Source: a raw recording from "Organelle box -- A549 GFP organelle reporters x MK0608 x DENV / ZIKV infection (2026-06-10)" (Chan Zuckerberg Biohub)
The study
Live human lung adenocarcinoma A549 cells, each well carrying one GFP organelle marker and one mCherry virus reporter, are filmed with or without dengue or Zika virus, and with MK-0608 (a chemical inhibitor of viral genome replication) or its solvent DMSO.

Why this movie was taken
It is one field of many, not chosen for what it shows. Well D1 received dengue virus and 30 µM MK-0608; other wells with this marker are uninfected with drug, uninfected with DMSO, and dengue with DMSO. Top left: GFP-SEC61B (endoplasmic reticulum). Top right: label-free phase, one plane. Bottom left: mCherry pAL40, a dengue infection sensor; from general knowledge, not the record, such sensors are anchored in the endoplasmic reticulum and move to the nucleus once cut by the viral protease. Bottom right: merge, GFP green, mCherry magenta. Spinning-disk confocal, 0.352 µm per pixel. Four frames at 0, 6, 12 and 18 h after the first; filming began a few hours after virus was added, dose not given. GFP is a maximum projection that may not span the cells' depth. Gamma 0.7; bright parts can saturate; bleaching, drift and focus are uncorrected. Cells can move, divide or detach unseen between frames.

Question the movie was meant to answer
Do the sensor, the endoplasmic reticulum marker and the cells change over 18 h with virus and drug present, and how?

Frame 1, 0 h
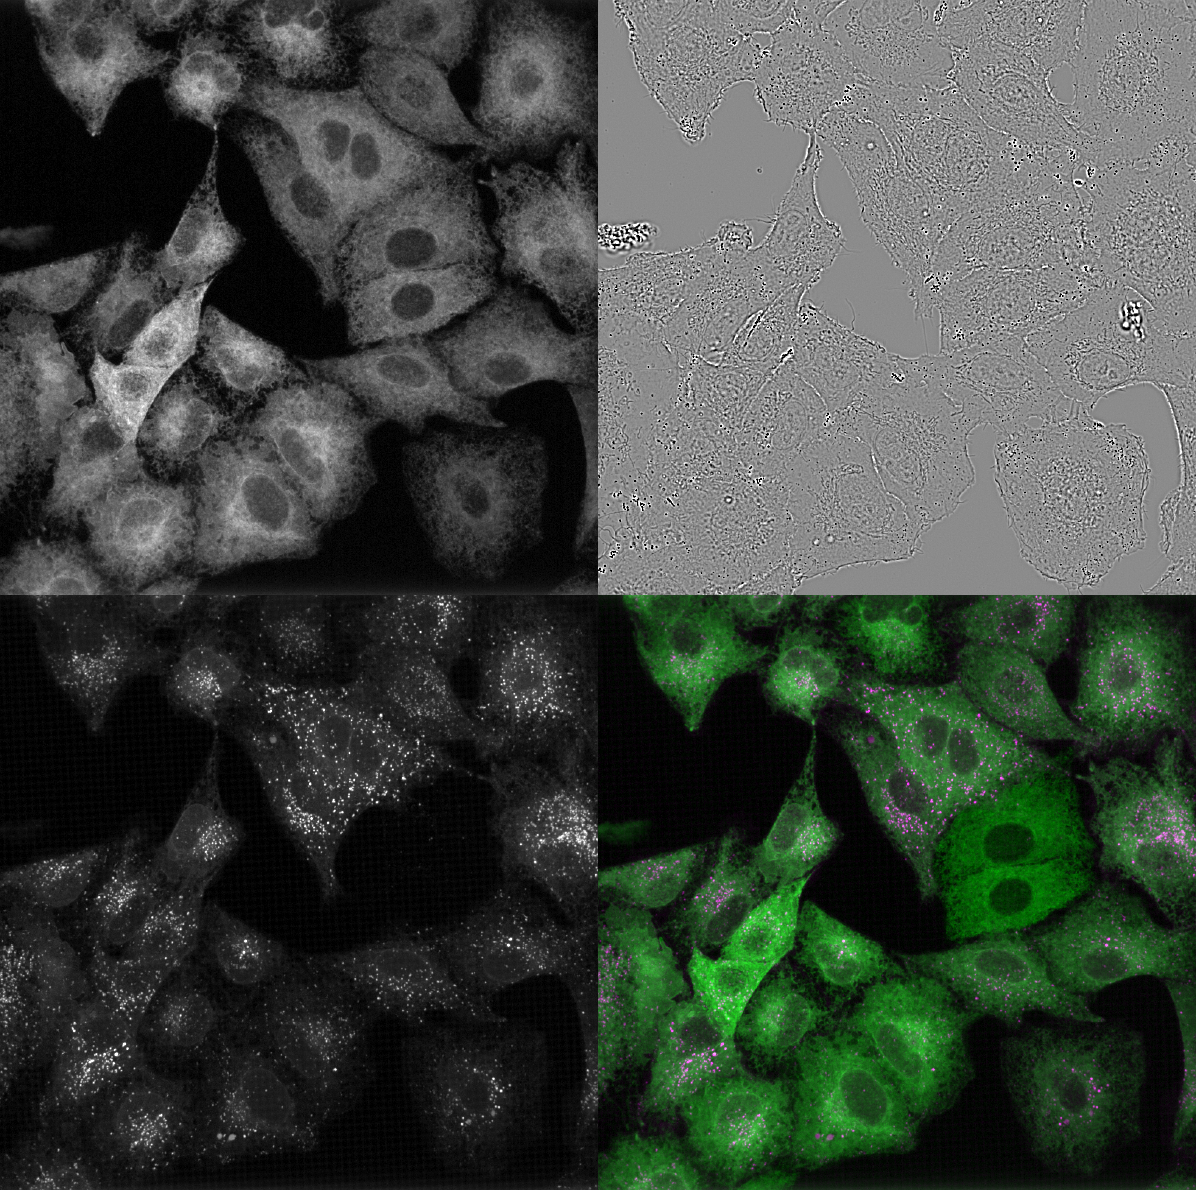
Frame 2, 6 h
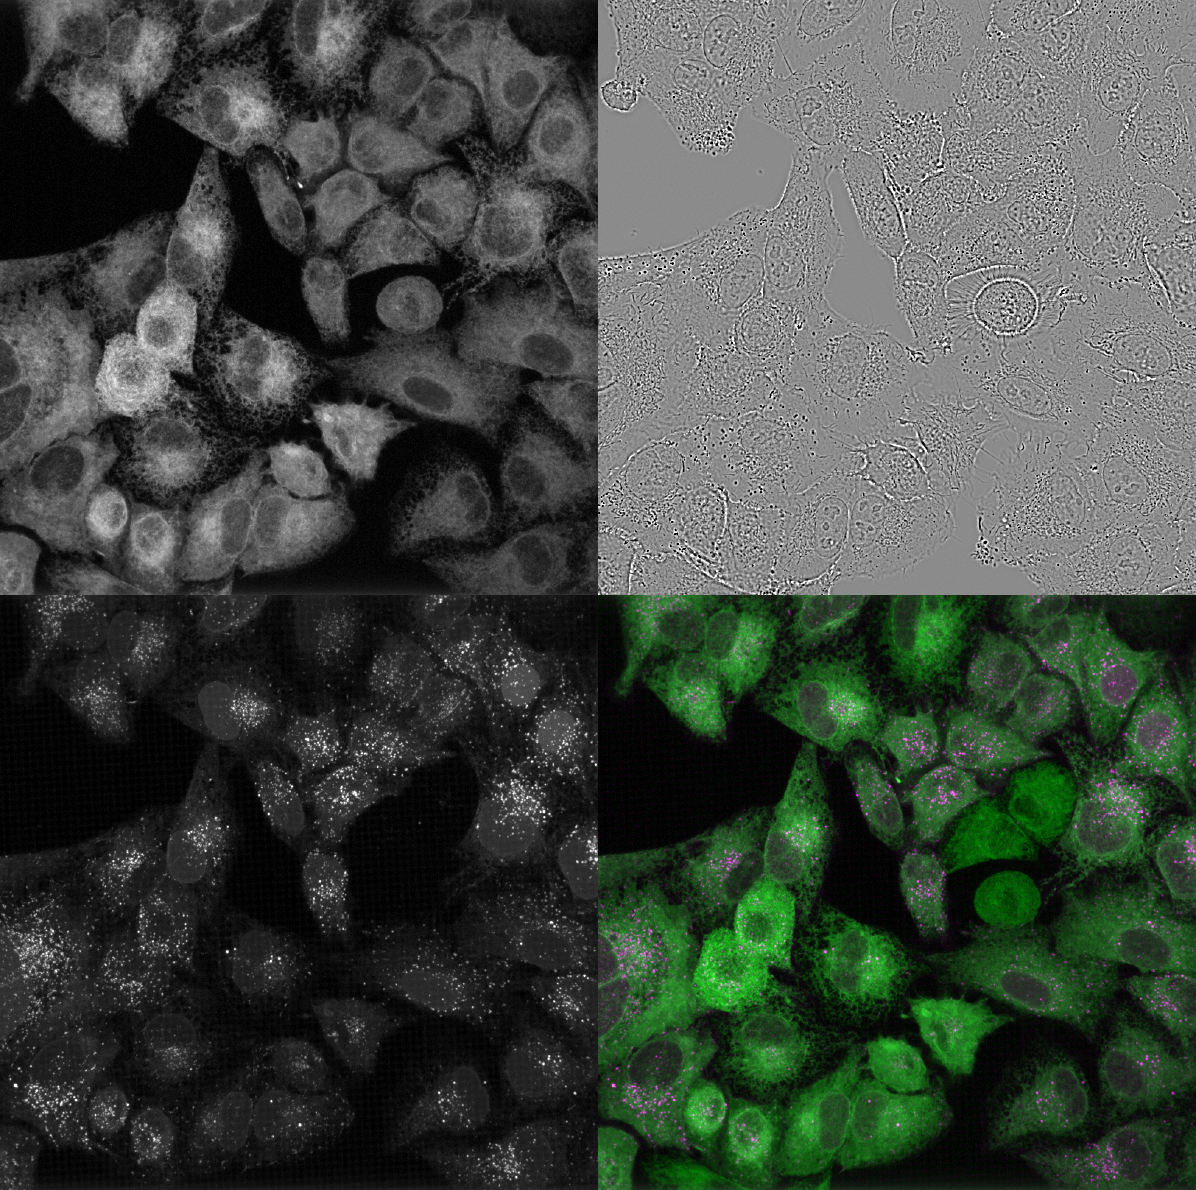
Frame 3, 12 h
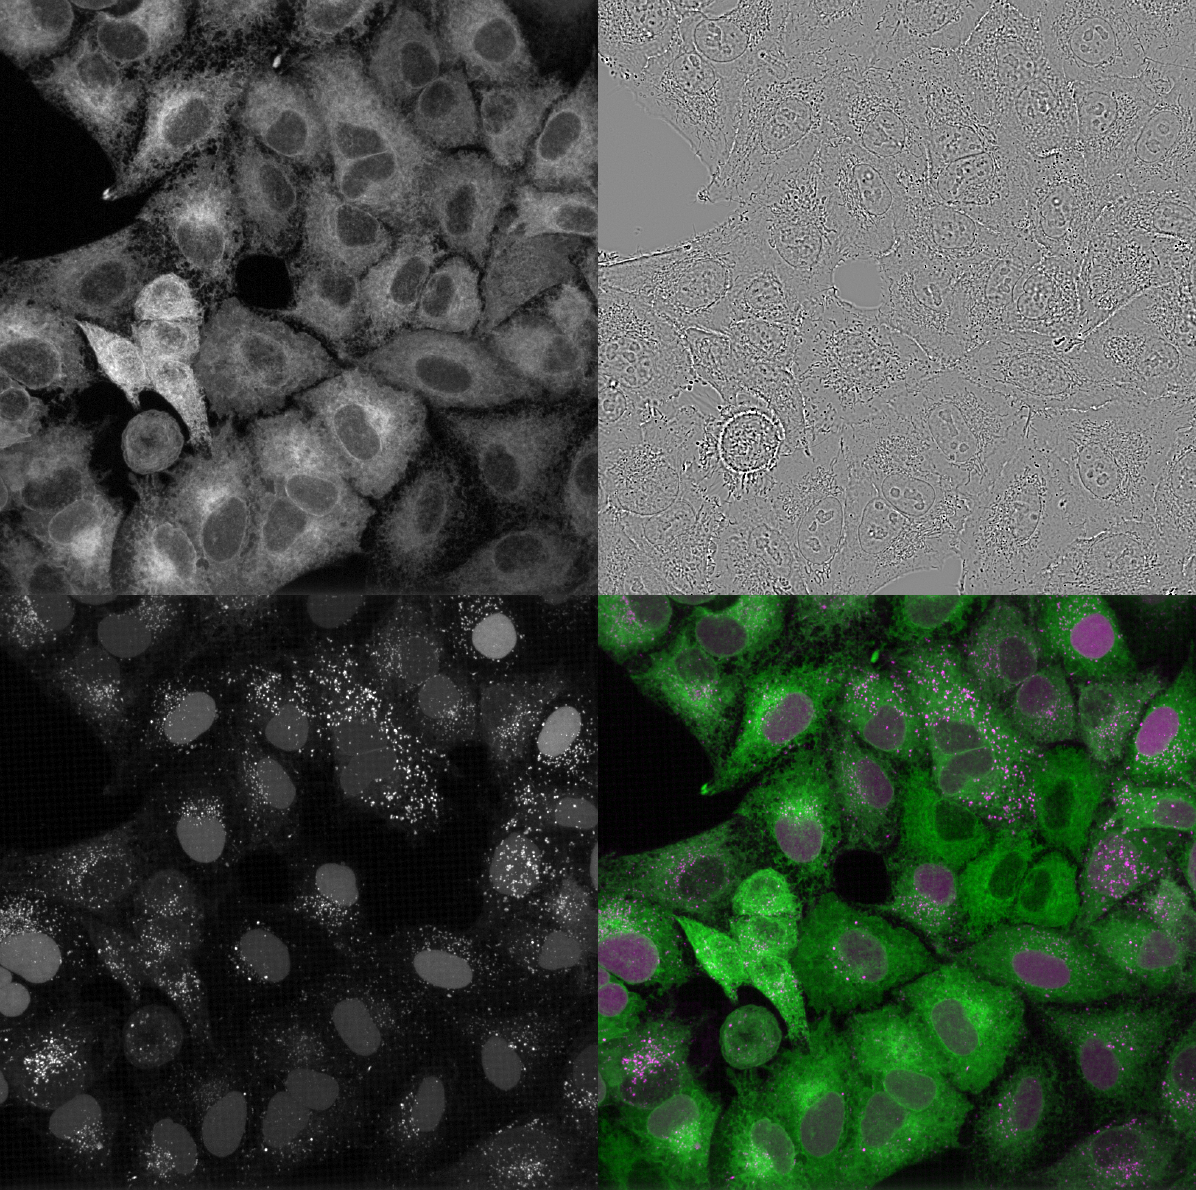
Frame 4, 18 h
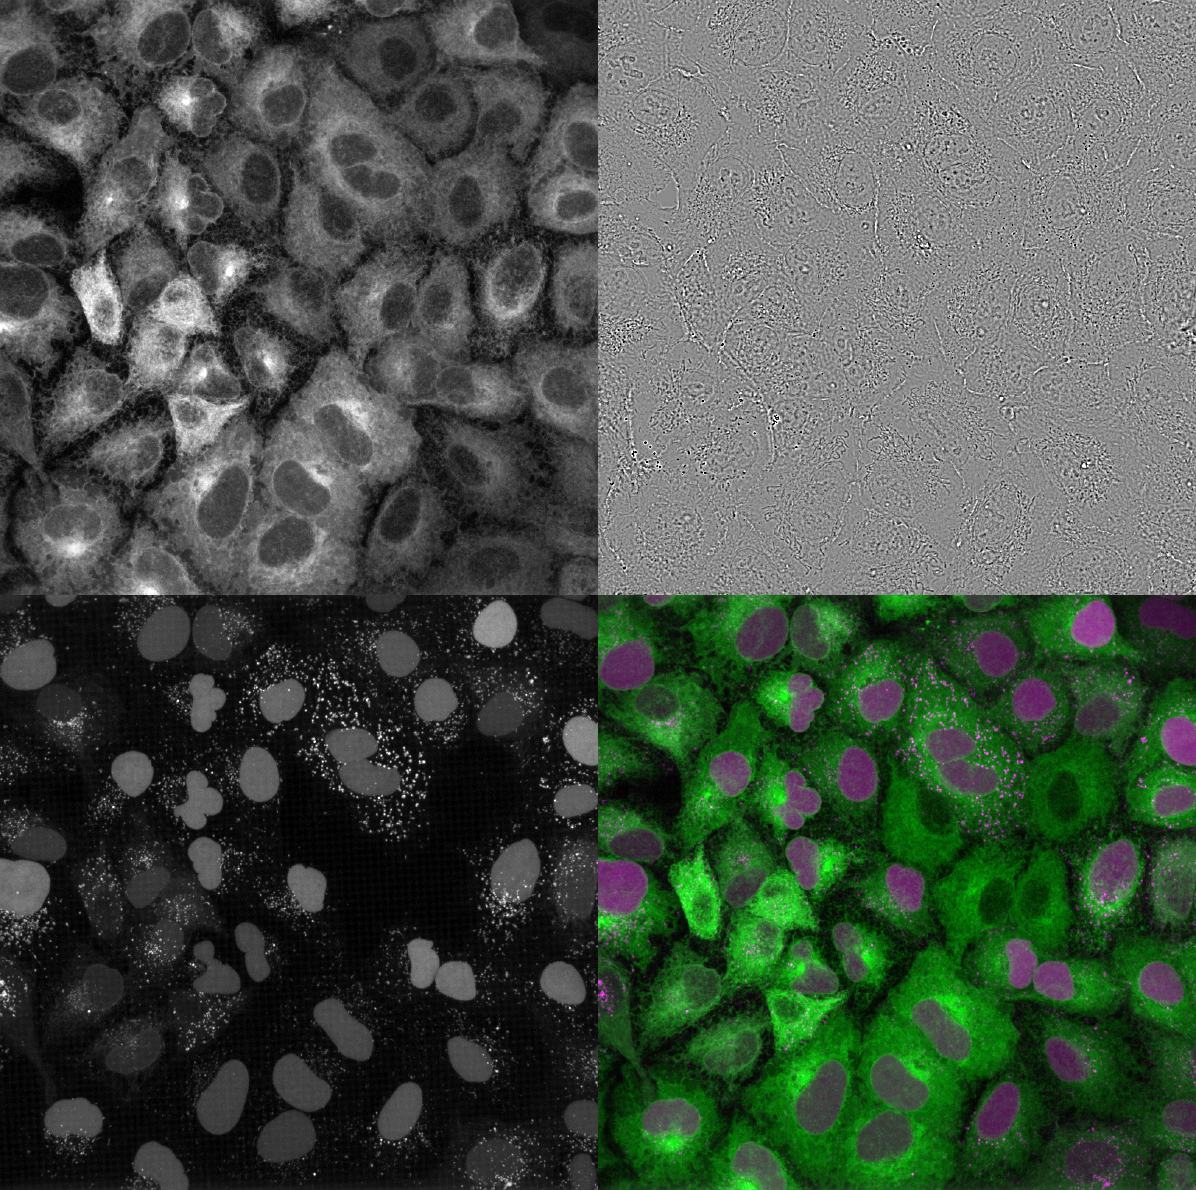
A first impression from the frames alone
Nuclei become deeply lobed around a dense SEC61B core within one 6 h interval. At 18 h five compact cells hold a SEC61B mass with an intense core, and their mCherry-filled nuclei are indented or split into two or three lobes that face it. No comparable cluster of lobed nuclei is visible there at 12 h, so the shape probably arose in under 6 h, unless the cells moved in. Flaviviruses are known to concentrate ER beside the nucleus, and dense masses appear earlier in untreated infection, so infection is the leading link. The ER mass may press on the nucleus, microtubule or dynein forces at the centrosome may gather ER and deform the nucleus together, or a faulty mitotic exit may have left a multilobed nucleus. Some uninfected nuclei are also lobed, so the bending itself is not yet tied to virus.

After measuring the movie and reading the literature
Lobed nuclei beside dense ER occur without virus
In a dengue-infected, drug-treated well, five crowded cells end with dented or lobed nuclei facing a bright knot of endoplasmic reticulum, but both uninfected films checked also show lobed nuclei around an ER patch, so virus is not needed for the lobing.

Tests the claim needs were mostly unavailable. No cell can be tracked across the 6 h gap; nothing marks centrosome, microtubules, lamin or viral RNA; and a blinded, density-matched count of lobed nuclei was not possible. The one unselected test that could be run was weak for this well (below).

The cells are real. At 18 h five compact cells in the dengue plus MK-0608 field carry a very bright SEC61B core with the concave or notched side of the nucleus towards it. Three nuclei are deeply lobed (solidity 0.79-0.91), one is bilobed and one only dented. The SEC61B rim and mCherry fill agree, so display scaling does not explain the outlines, though overlap in projection could mimic the split nucleus. No such cluster is there at 12 h, but arrival from elsewhere is not excluded. A rounded cell nearby at 12 h and two pairs with similar sensor levels make division plausible, not shown.

The controls decide most of it. At least ten lobed or notched nuclei around an ER patch, several with two to four lobes, were picked by eye in two of two uninfected films, one with drug and one with vehicle. Lobing therefore needs neither virus nor drug in these films. Whether infection makes it commoner or deeper was not measured.

Core brightness is a less secure difference. In hand-picked lobed cells the core/ring ratio was 1.28-1.86 in ten uninfected, 2.17-2.58 in the five main cells (saturated, lower bounds) and 1.97-4.20 in five dengue plus vehicle cells. Core size overlapped. When every SEC61B maximum was measured at 18 h, ratios of 2 or more made up 38/66 and 42/65 in dengue plus vehicle, 21/91 and 20/76 in dengue plus drug, and 18/102 and 8/89 in uninfected fields. The vehicle wells stand out; the drug-treated wells barely do, and many of their hits are cell borders. Infection-linked ER gathering in the five cells is likely but inferred, and cell thickness in projection may add to the contrast.

At least two bright cores lie beside smooth nuclei, and uninfected nuclei lobe without one, so an ER mass is neither necessary nor sufficient for lobing here. A shared pull around the centrosome in crowded, perhaps newly divided cells is my preferred account, untested.

There is no source paper. Zika viroplasms built around the centrosome, beside bean-shaped nuclei, with similar DENV-2 viroplasms, are in print (PMC8699624), as is perinuclear ER concentration by dengue (PMC10754076). Little is left as new.

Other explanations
These overlap. ER mass presses on the nucleus: about 15% as main cause. For: concavity faces the core; Zika viroplasms sit beside bean-shaped nuclei. Against: 10 lobed uninfected nuclei lack such a bright core; at least 2 cores sit by smooth nuclei. Untested: order of events.
Centrosome/microtubule forces gather ER and shape the nucleus together: about 40%. For: central, aster-like ER and concave side facing it, also without virus. Against: nothing marks centrosome or microtubules.
Recent or faulty mitosis contributes: about 35%. For: one rounded cell at 12 h, two pairs with matched sensor level. Against: no tracks; levels not unique; faulty exit not seen. Nuclear lobulation after disturbed telophase is published.
Cells moved in already lobed: about 20%; not excluded.
Infection raises the frequency or depth of lobing above baseline: open; not measured.
Projection: two overlapping nuclei could mimic the split nucleus and possibly the bilobed one; unlikely for the clovers (continuous rim and fill). Projection can also brighten a tall, compact cell's centre, so some of the core contrast may be cell thickness.
MK-0608: not needed, as lobing occurs with vehicle, infected or not.

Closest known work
Nearest, PMC8699624 (opened, one 12,000-character part read): Zika in SNB19 cells makes a spherical or toroidal perinuclear ER viroplasm with the centrosome at its core; the nucleus is 'typically distorted into a concave bean-like shape adjacent to the viroplasm'; DENV-2 forms similar viroplasms, more slowly. Same: juxtanuclear ER mass facing a concave nucleus in flavivirus infection. Differs: cell line, inhibitor present, lobed rather than bean-shaped nuclei, and here lobing also in uninfected controls.
PMC10754076 (opened, part read): Zika and dengue concentrate ER in perinuclear compartments, live imaging in HeLa. Differs: the part read does not address lobing; its abstract says compartment dynamics are independent of microtubules.
PMC4350100 (opened, passages): nuclear lobulation in HeLa after YB-1 loss, by misplaced microtubules when the nucleus re-forms. No virus.
PMC3447744 (not opened; search text): cytomegalovirus, kidney-shaped nucleus around the assembly compartment.
Left as new: only that five such cells occur in a drug-treated dengue field, a descriptive case.

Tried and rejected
Unselected core/ring ratio over all SEC61B maxima: separates dengue+DMSO from uninfected but hardly dengue+drug; many hits are cell borders. It weakened the hand-picked contrast of a check, so the earlier claim was narrowed.
Core size (half-radius): overlaps with uninfected, so 'tight' was dropped.
Automated nuclear solidity across movies: rejected; touching nuclei merge, cytoplasmic sensor is mis-segmented, uninfected nuclei have no fill.
Field-wide SEC61B peak count: rejected; edges and debris.
Sister matching by sensor level: suggestive only.
Keyword reading of two papers returned no match; parts were read by offset.

